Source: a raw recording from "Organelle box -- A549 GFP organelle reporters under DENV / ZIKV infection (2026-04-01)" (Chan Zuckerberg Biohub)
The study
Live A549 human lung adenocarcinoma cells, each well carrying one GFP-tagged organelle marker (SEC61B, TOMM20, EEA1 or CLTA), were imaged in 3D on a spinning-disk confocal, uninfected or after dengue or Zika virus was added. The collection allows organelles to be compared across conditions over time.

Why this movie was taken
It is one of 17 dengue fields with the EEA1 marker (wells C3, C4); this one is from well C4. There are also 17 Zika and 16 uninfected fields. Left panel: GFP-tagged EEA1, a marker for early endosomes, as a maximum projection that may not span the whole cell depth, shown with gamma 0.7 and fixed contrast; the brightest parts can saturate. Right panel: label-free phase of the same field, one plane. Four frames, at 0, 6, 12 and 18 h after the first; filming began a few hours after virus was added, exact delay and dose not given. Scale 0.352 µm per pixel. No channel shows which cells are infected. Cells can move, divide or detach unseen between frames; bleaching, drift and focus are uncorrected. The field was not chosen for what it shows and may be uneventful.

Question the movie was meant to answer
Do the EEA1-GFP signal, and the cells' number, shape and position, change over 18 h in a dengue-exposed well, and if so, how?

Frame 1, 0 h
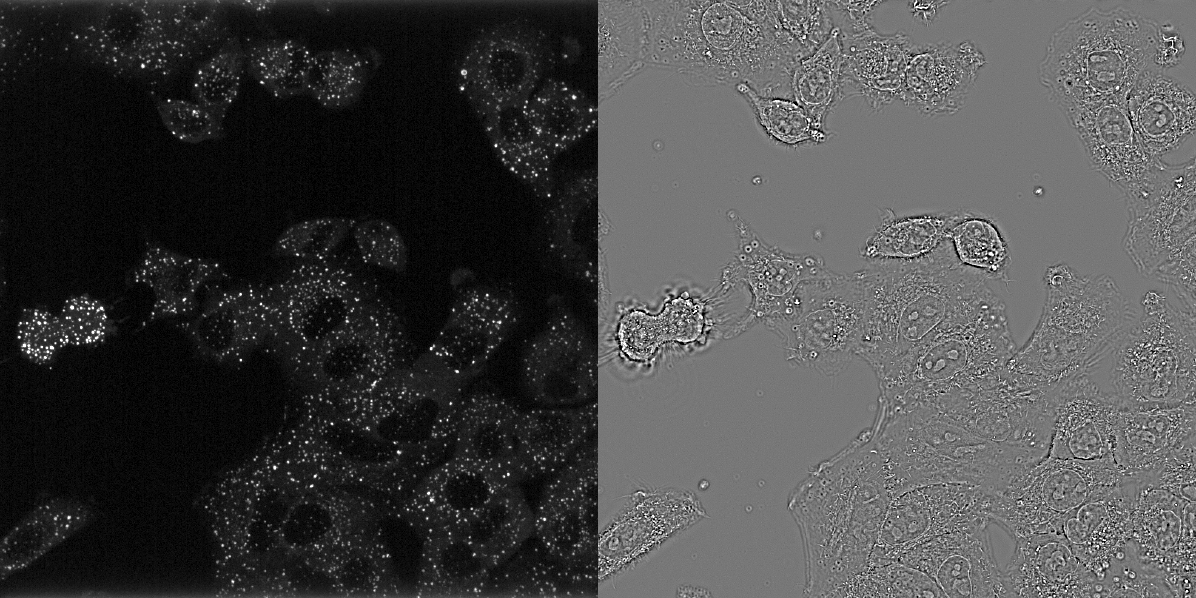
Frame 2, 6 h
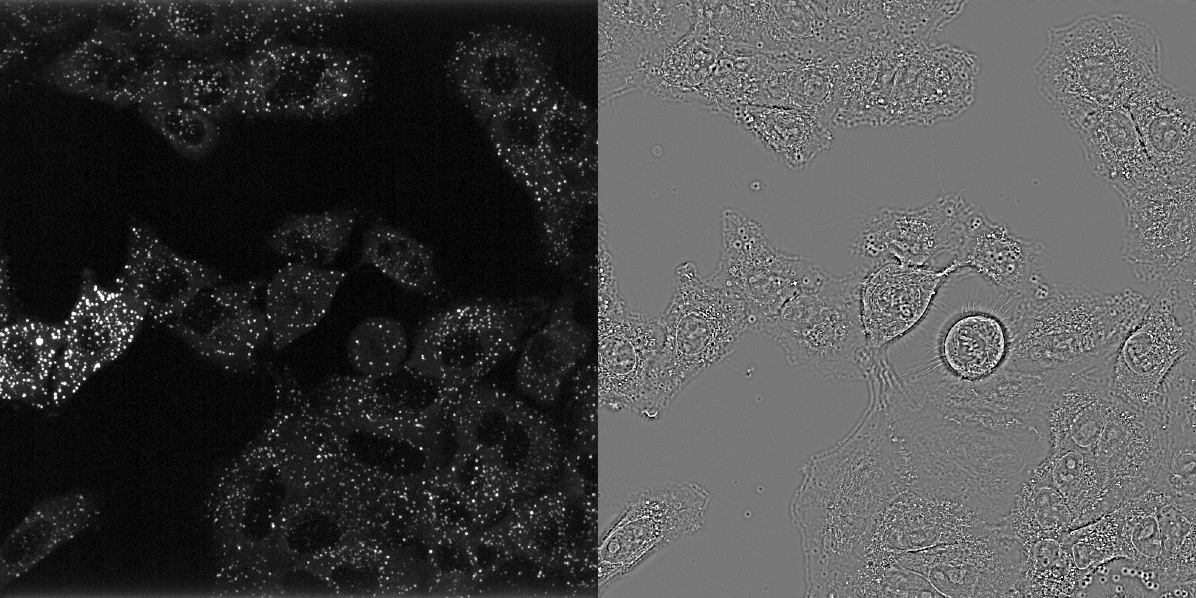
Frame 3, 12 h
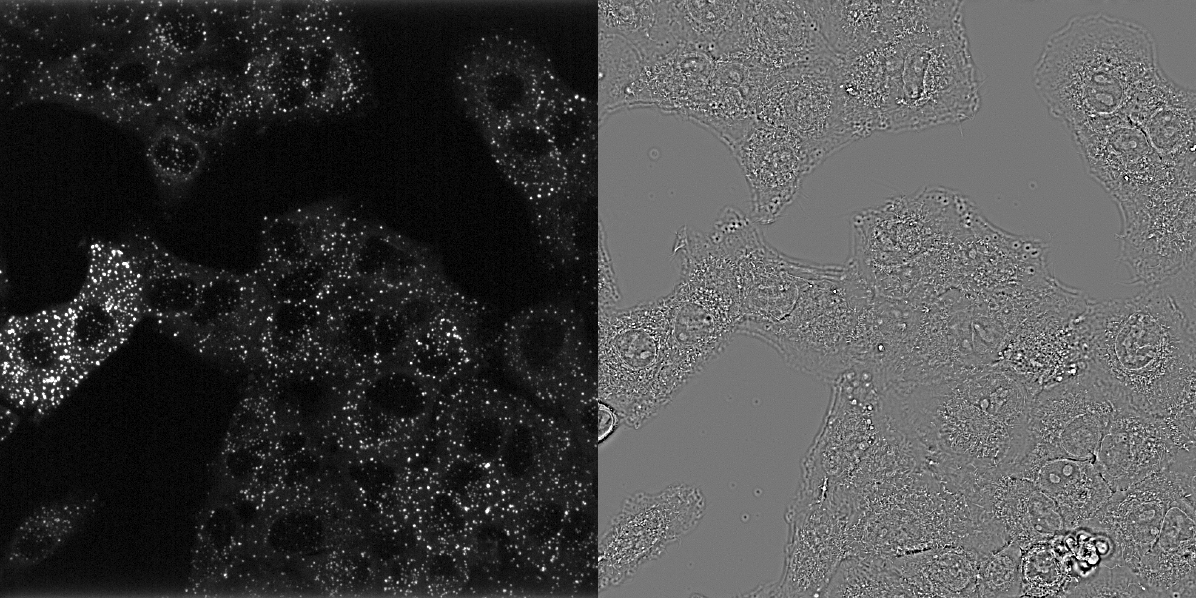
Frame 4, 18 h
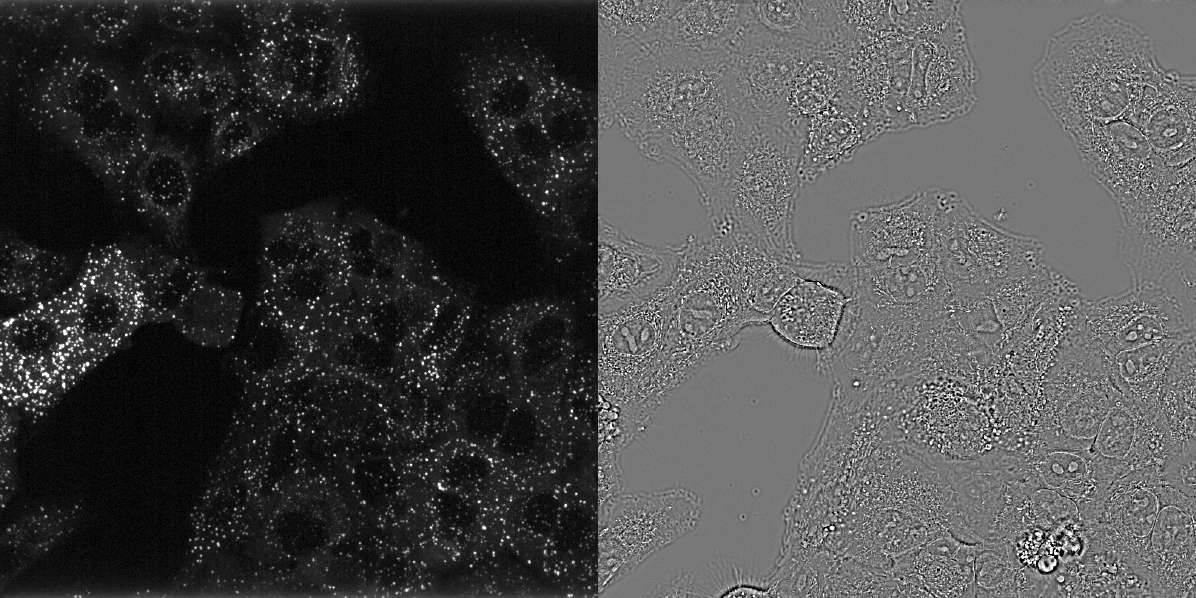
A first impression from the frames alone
Rounded, probably mitotic cells carry few EEA1 puncta over an even haze. Seen: the sphere at 6 h and the compact bridge cell at 18 h have about 17 and 19 puncta, against 50 to 80 in flat cells. The remaining puncta are about as bright as usual, and haze fills the nuclear gap. The contracted neighbour at 6 h looks similar but milder. Inference: EEA1 may leave most endosomes all-or-none at mitotic entry, for example through loss of PI3P, instead of all endosomes dimming together. The few that stay bright could be a resistant subset. Alternatives are endosomes clustering below resolution, or a projection that misses part of a tall cell. The notes report the same look in an uninfected field, so virus is not required.

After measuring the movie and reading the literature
Dividing cells show fewer early-endosome spots
In 8 of 9 rounded, apparently dividing cells, early-endosome (EEA1) spots were sparser than in flat cells of the same frame, with or without virus, but the images may cover only part of these tall cells, so a real loss is not shown.

The deciding test, a count through the full depth of each cell, cannot be run here: the archive's projection may not span a tall cell. What follows separates what is seen from what it may mean.

Seen: the cells in question are very probably dividing. The 6 h sphere has retraction fibres, condensed lumps and no nuclear outline; the 18 h cell is similar but less round. Seven more such cells occur in an uninfected, a Zika and a second dengue field. The two main cells have 17 and 22 EEA1 puncta, against 68 in a flat neighbour. Compared with flat cells of the same frame, 8 of 9 mitotic cells are sparser and one is not (1.11). The pooled density is 0.67 of normal (95% CI 0.57-0.77). Planted spots are found equally well in both cell types. Both uninfected cells scored show it, so virus is not needed.

The reader was right that surviving puncta in the two main cells are about as bright as usual (1.09, 0.93), but 6 of the other 7 cells have dimmer puncta. The haze is even but not consistently raised: lower than in flat cells in 6 of 9, higher in 3.

Untested: the cause. The projection could have produced much of this. Puncta are not arranged as in a whole sphere seen from above, which fits a slab through the middle, or exclusion from the spindle. A slab of about 3 µm would by itself hide most puncta; this is a calculation, not a measurement. Two compact interphase cells in the same frame, and 4 of 10 recently divided daughters, are just as sparse, so sparseness is not specific to mitosis. Against geometry alone, rounded non-mitotic cells keep more puncta (9.7 v 5.4 per 100 µm2; 5 measurements of 4 cells), though they may be less tall and their puncta are no brighter than the mitotic ones.

I favour partial sampling of tall cells (about 50%), with real graded loss next (about 30%). All-or-none loss fits worse than dimming or a mixture, but resampling by cell does not exclude it (35% of resamples favour it over dimming); I give it about 10%.

The nearest paper opened, review PMC4756281, already says RAB5-positive endosomes decrease as mitosis progresses. What is left as new is an EEA1 spot count in nine live A549 cells, with depth unresolved. The archive's stacks and virtual nuclear stain could settle it.

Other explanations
1) Real graded loss of EEA1 from mitotic endosomes, about 30% as main cause. For: mitotic cells are sparser than 5 measurements of 4 rounded non-mitotic cells (5.4 v 9.7 per 100 µm2, p=0.002; punctate fraction 0.25 v 0.31, p=0.03), and dimming x0.85 with thinning x0.8 fits best. Against: puncta are no dimmer than in those rounded non-mitotic cells (p=0.80), and count does not clearly differ from daughters (p=0.07), so the dimming may come from cell height; haze not consistently raised.
2) All-or-none loss with a bright resistant subset (the reader's idea), about 10%. For: brightness is kept in the reader's own two cells. Against: pure thinning fits worse than dimming (670.5 v 674.5; mixture 678.9), and the brightest puncta are lost most (ratio 0.41 at threshold 32 v 0.75 at 4). Not excluded: thinning beats dimming in 35% of resamples by cell.
3) Clustering below resolution, about 5%. Against: no gain in brightness in 7 of 9 cells.
4) Detection, saturation or display, about 4%. Against: planted-spot test; saturated pixels 0.08-0.21%.
5) Dengue, about 1%: seen in both uninfected cells scored.

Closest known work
Nearest, PMC4756281 (review; passages read): early endosomes disperse in the cytoplasm at mitotic entry and the amount of RAB5-positive endosomes decreases as mitosis progresses (citing Serio 2011, Lanzetti 2012, not opened). Same: fewer early endosomes in mitosis. Left as new: EEA1 itself, living A549, spot counts and brightness, with depth unresolved.
PMC6163544 (passages read): EEA1 is found on RAB5 vesicles in the mitotic cytoplasm, less on spindle vesicles, which carry APPL1. Same: EEA1 endosomes remain, and avoiding the spindle would fit the outward-shifted puncta. Differs: U2OS, colocalisation; no count against interphase in the passages read.
PMC7808676 (searched for EEA1/Rab5; abstract): CDK1 and Aurora suppress endosomal degradation and recycling in division; no EEA1 spot result found.
PMC4381249 (opened, no match for mitosis or CDK1).
PMC8946653 (abstract only): Vps34 inhibition makes PI3P-binding modules leave membranes; drug, not mitosis.
PMC2198941 (abstract and opening only): cell volume and membrane recycling fall in mitosis.

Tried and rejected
Some control outlines were misplaced at first; corrected and redrawn on phase. Pooled KS tests, the disc p values and the first fit treat spots or discs as independent and include very bright cells; the cell bootstrap and same-frame, bright-cell-excluded comparison replace them. An earlier claim that all nine cells fall below the interphase median held for the pooled reference but not within frame (8 of 9). One analysis returned nothing and was rerun. Two uncertain rounded cells were kept out of the nine. Cells could not be followed reliably before and after mitosis at 6 h spacing. All outlines were drawn by hand and not blinded to GFP. A classic paper on mitotic partitioning did not surface; an id tried from memory was not available.

